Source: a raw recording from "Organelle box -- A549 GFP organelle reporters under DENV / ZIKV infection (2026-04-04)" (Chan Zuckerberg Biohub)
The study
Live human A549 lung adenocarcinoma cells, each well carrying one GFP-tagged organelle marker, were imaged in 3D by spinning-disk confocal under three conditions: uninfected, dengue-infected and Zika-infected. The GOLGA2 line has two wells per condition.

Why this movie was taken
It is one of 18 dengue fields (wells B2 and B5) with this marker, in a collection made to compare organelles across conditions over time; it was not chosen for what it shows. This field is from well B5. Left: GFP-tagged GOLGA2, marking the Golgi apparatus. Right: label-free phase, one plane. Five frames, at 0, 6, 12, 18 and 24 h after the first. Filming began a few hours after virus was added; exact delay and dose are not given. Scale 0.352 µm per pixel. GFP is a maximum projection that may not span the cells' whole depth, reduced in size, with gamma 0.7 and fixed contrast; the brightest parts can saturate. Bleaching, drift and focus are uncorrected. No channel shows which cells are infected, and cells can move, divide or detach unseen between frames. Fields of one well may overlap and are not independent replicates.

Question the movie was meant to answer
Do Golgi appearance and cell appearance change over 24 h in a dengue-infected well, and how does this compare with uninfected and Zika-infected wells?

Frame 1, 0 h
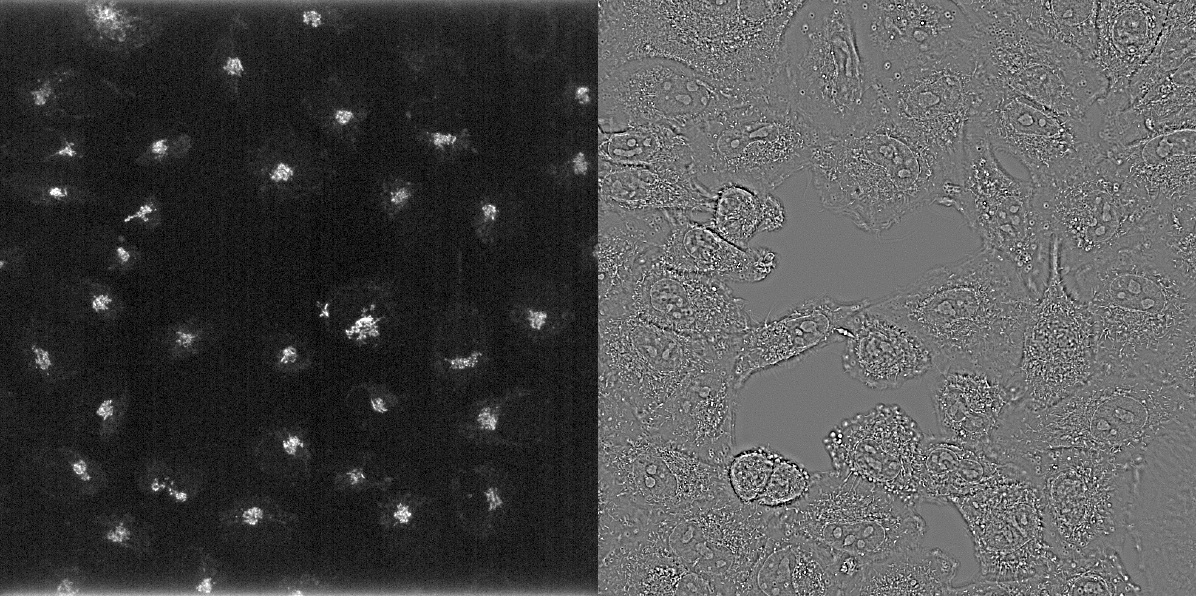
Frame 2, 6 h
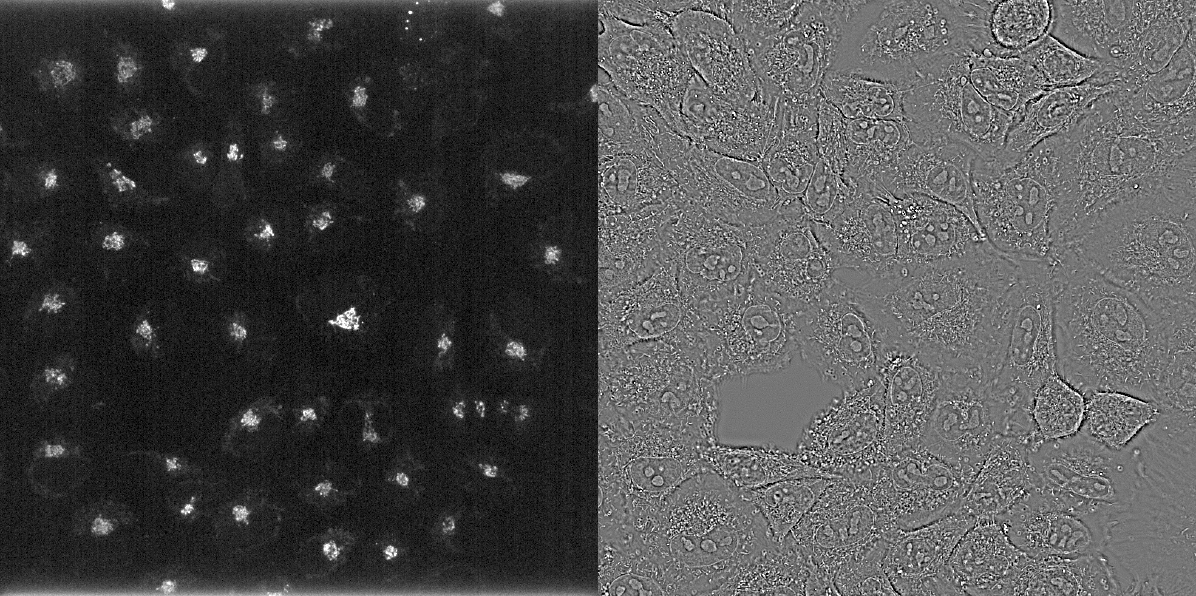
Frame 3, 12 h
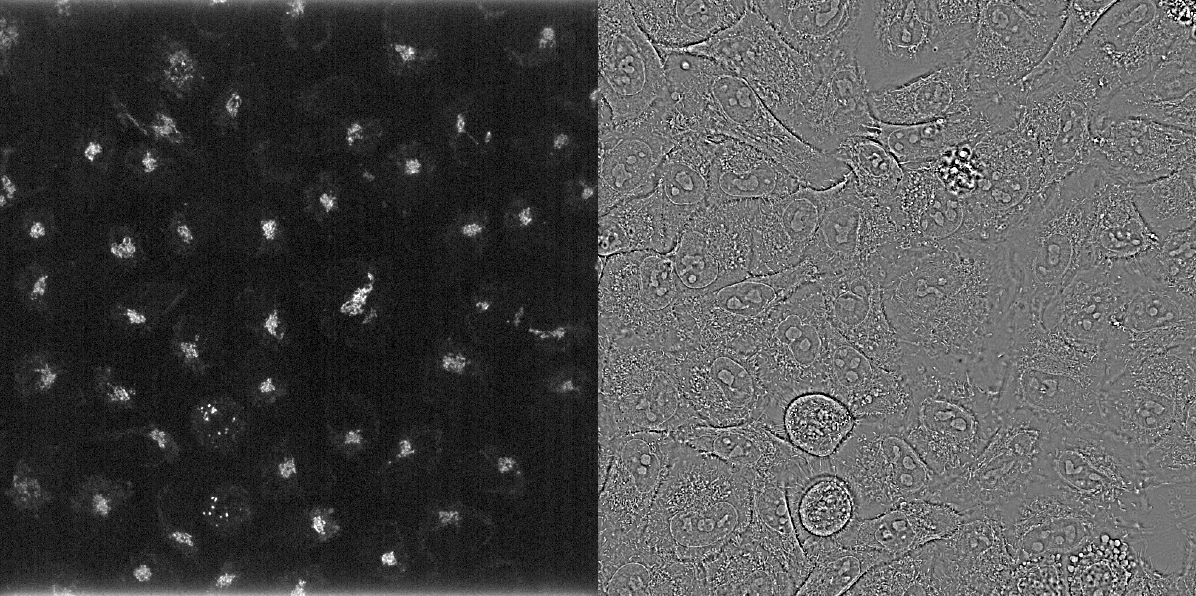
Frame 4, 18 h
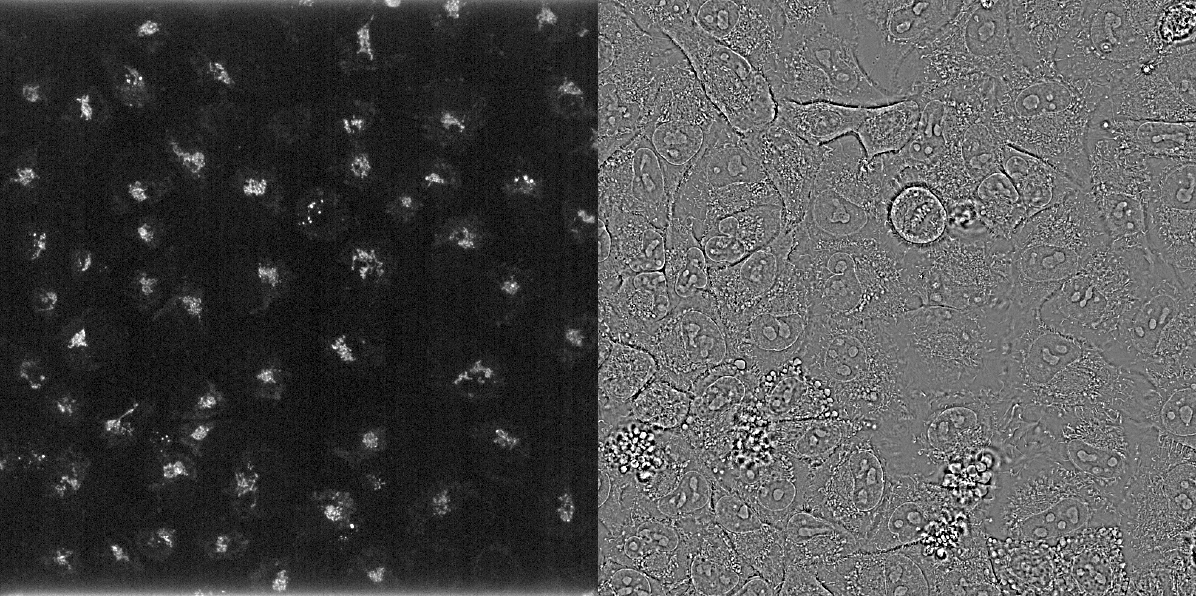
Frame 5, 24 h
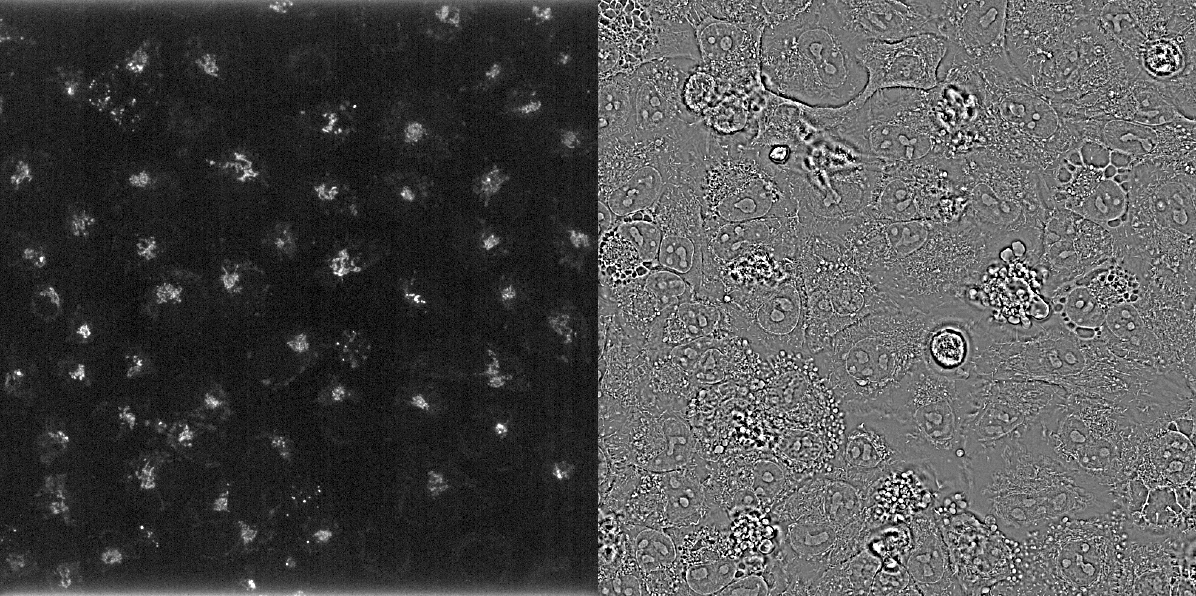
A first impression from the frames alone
Large vacuoles appear in scattered cells within one six-hour interval. Seen: at 24 h several attached cells are filled with large clear vacuoles, in one case wrapped around a visible nucleus. No comparable cells are evident at 18 h. Some keep a cohesive GOLGA2 cluster and lack grape-like blebs, so vacuolation looks like a separate state from blebbing. Known: Zika causes paraptosis-like ER vacuolation in other cells (PMC6971992). Inference: swollen ER or endosomes arising at a late threshold of infection or stress. The GOLGA2 label does not show the vacuoles' origin.

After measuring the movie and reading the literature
Large clear vacuoles late in dengue-exposed lung cells
In all three fields examined from two dengue-exposed wells, a few attached cells held many large clear bubbles at the last time point, while neither of two uninfected fields showed such a cell; the cause was not tested.

What could not be tested comes first: infected cells are unmarked, no ER or endosome label is present, and six-hour sampling cannot show a threshold. The automated clustered count also failed to track the vacuolated cells: in the main field only 6 of its 29 hits at 24 h fall in one (a check positions against). Recognition therefore rests on unblinded inspection.

What is seen is nevertheless plain. At 24 h about six flat, attached cells in this field have their cytoplasm divided into clear, bright-walled chambers around a nucleus with normal-looking nucleoli. None is visible at 12 or 18 h. The phase panel is one plane, so projection or averaging did not create them, although earlier vacuoles outside the plane could be missed. Nucleoli are sharp at both times, and neighbours lack vacuoles.

Such cells are present at 24 h in 3 of 3 dengue fields, from both wells, and in 0 of 2 uninfected fields, one of them sharp and confluent. Total compartment counts agree in direction: 61, 33 and 18 in dengue, 14 in Zika and 1 in each control. But these include debris and so mostly reflect general damage; clustered counts were 29, 1 and 2 in dengue and 0 in Zika. Diameter did not separate vacuoles from control texture. One dengue cell in the sister field had large crescent cavities at 18 h, so the abrupt onset describes the main field only.

The best reading is late, virus-associated vacuolation, probably of ER. The Zika field has about three cells with related, mostly larger cavities, and ER-derived vacuolation is described for Zika and in infected myoblasts. Swollen endosomes remain a serious rival, as does an indirect response: dengue exposure vacuolates blood monocytes, linked to TNF-alpha.

Whether vacuolation is separate from blebbing is open. Most vacuolated cells lack blebs, but blebbing appears earlier in the field and no cell was followed. Some vacuolated cells keep a compact Golgi patch and others show fragments; this was not measured.

The record has no paper and does not mention the change. The nearest paper opened is the Zika review, PMC6971992. What may be new is the same appearance in dengue-exposed A549 cells, but the primary Zika paper could not be read and searches covered titles and abstracts. The collection's NCLN (ER) and LAMP1 lines, listed in the record, offer the direct next test of where the vacuole walls come from.

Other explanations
1. Endolysosomal or macropinocytic swelling (about 0.3): looks the same in phase; a Golgi label cannot exclude it.
2. Crowding, depletion or light stress (about 0.15): the confluent B4 control has none at 24 h, but well differences remain.
3. Indirect response to dying neighbours or cytokines (about 0.2, within the virus-associated share): debris lies nearby; untested.
4. A stage of the blebbing sequence rather than a separate state (about 0.4): blebbing is present from 12 h, before vacuolation; most vacuolated cells lack blebs, but none was followed.
5. Focus, plane choice or phase reconstruction (about 0.05): nucleoli are sharp in both frames and neighbours lack vacuoles. The phase panel is a single plane, not a projection or average, so it cannot stack structures, but earlier vacuoles above or below it could be missed. Reconstruction can sharpen walls and darken interiors, but did so in no uninfected field.
6. Extracellular pockets (about 0.05 for chambered cells; more plausible for the large crescents in Zika and in DENV2_2 at 18 h).

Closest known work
Nearest opened: PMC6971992 (passages), a review citing time-lapse and EM of extensive ER-derived vacuoles and paraptosis-like death with Zika. Same: large vacuoles in infected cells. Differs: Zika, origin shown by EM; the passages returned do not report such vacuoles for dengue. Left as possibly new: the same appearance in dengue-exposed A549 cells.
PMC7508361 (passages): Zika in human myoblasts, strong vacuolization and ER changes at 48 h, no TUNEL staining; says generality is unclear. Differs in virus and cell.
PMC8121593 (passages): dengue in whole blood, vacuolated monocytes at 24 h (82.5% against 24.1% mock), linked to TNF-alpha. Same virus; differs in phagocytes, stained smears and no virus release.
PMC5470047 (primary Zika report): attempted, not readable, so any dengue comparison there is unchecked.
PMC9555206 (abstract only): Zika vacuoles in neural progenitors, reduced by heparin.
PMC3847886 and PMC4823927 (abstract openings only): dengue and ER stress; vacuoles not mentioned in the text shown.

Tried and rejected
Watershed diameters: similar in uninfected texture, not used. Clustered-compartment count: mostly debris, misses the clearest cells, and does not rise steadily in DENV2_2 or DENV_1; not used as proof. Hole-filling detectors: also count debris. A dengue-versus-Zika difference in chamber shape: dropped as a claim, since only one Zika field was opened and a DENV2_2 cell and the lower-right main cell also have large cavities. Following cells from 18 to 24 h: same-position crops show moved or different cells. Golgi dispersion: viewed, not measured. A folder other5 was listed but not analysed, as it was not among the five opened movies. Topic searches found no dengue A549 vacuolation report in titles or abstract openings; full texts were largely not searched.

